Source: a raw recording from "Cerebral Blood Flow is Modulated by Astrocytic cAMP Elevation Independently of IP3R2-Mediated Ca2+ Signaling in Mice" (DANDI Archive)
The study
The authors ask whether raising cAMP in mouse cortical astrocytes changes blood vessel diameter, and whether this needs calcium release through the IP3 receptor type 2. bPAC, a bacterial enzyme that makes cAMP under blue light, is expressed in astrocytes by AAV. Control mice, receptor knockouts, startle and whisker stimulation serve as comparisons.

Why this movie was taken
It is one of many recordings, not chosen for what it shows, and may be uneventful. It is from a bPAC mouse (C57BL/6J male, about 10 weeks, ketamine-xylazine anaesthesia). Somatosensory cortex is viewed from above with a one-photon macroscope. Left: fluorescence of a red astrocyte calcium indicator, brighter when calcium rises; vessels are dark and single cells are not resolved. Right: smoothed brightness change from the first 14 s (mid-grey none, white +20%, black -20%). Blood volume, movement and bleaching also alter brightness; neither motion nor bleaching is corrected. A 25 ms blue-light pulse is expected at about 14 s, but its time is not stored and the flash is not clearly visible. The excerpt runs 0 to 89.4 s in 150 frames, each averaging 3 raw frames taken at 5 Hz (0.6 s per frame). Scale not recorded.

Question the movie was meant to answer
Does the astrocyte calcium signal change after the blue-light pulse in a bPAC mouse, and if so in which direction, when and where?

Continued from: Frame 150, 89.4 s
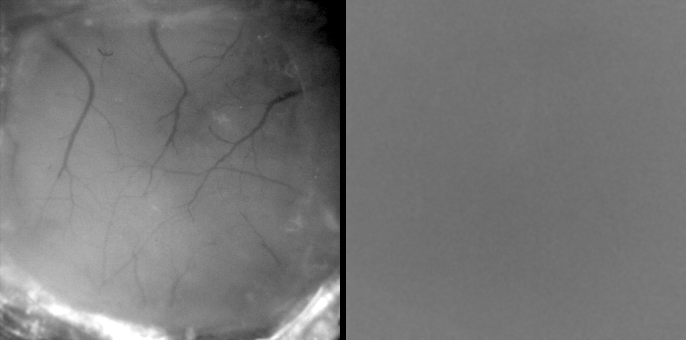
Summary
Cortical astrocytes tile the cortex and wrap its vessels. They raise cytosolic calcium by release from stores or entry, and pumps then clear it. bPAC should make cAMP in them after blue light; cAMP itself was not measured. The pooled astrocyte calcium signal stayed flat until 15.6 s. From 16.2 s it rose in one broad patch over the fine distal pial branches, reaching about 13% above baseline at 18.6 s and about 19% from 20.4 to 21.6 s, close to the map's ceiling. The surrounding cortex rose less and about 1 s later, and parts of it kept gaining until about 23 s. Every region spent about 8-9 s above half of its own peak, suggesting parallel activation with a graded delay rather than a slow cell-to-cell wave. The patch fell to about 8% by 27.0 s, crossed its starting level at about 34.5 s and stopped standing out by about 37 s. A shallow dip followed, about 2.5-3% below baseline from about 46 s to 89.4 s, with no second rise. The pial trunks showed no clear width change.

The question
Mostly answered for this mouse. The astrocyte calcium signal increased, beginning about 2 s after the expected pulse, strongest over the distal pial branches and weaker across much of the window. The flat map at 0.0 s, the bright patch at 18.6 s, the broad fading elevation at 27.0 s and its absence at 38.4 s show this. Direction and location are clear, but latency depends on an unstored pulse time. Seconds of growth exclude a leaked flash as the main cause. In comparison recordings, two control mice showed no rise at any place, only a slow dimming, while four other bPAC recordings, one of them from this same mouse, all rose from about 15.6-17.4 s, by 13% to more than 58%. That makes bPAC the likely cause and an effect of light on indicator or tissue alone unlikely. It does not show how cAMP reached calcium, whether released ATP or noradrenaline took part, or whether the type 2 IP3 receptor is needed. The late dip is not established as lower calcium.

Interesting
First, the patch centre reached half its peak at 17.9 s and cortex well outside it at about 19 s; the fall was delayed by about the same amount. Weaker stimulation may delay astrocytes, or a released messenger may spread; in cultured astrocytes a light-driven Gs-coupled receptor raised calcium mostly through released ATP (PMC4169180). The staggered timing is fairly certain, the mechanism is not. Varying light dose and spot size, with two-photon imaging and purinergic or adrenergic block, would test it.

Second, a separate band near the far window edge rose by 18.0-19.2 s and peaked near 8%, while the cortex between reached about 7%. Patchy bPAC, indicator expression or illumination is likely, and regional astrocyte differences are possible. The band is real but its contrast is small. Mapping light and both proteins by histology would test this.

Third, the dip outlasted the transient and was deepest where the signal had risen most. Control mice also dimmed by a median 2-3% by the end, but slowly and without a plateau, whereas here most of the fall followed the transient within 10 s and then levelled off. Depleted stores, lower resting calcium or more capillary blood could explain the quick part, with some bleaching beneath it. The dip is certain, its cause is open. Haemoglobin-corrected imaging, a store-calcium sensor and a second pulse would separate these.

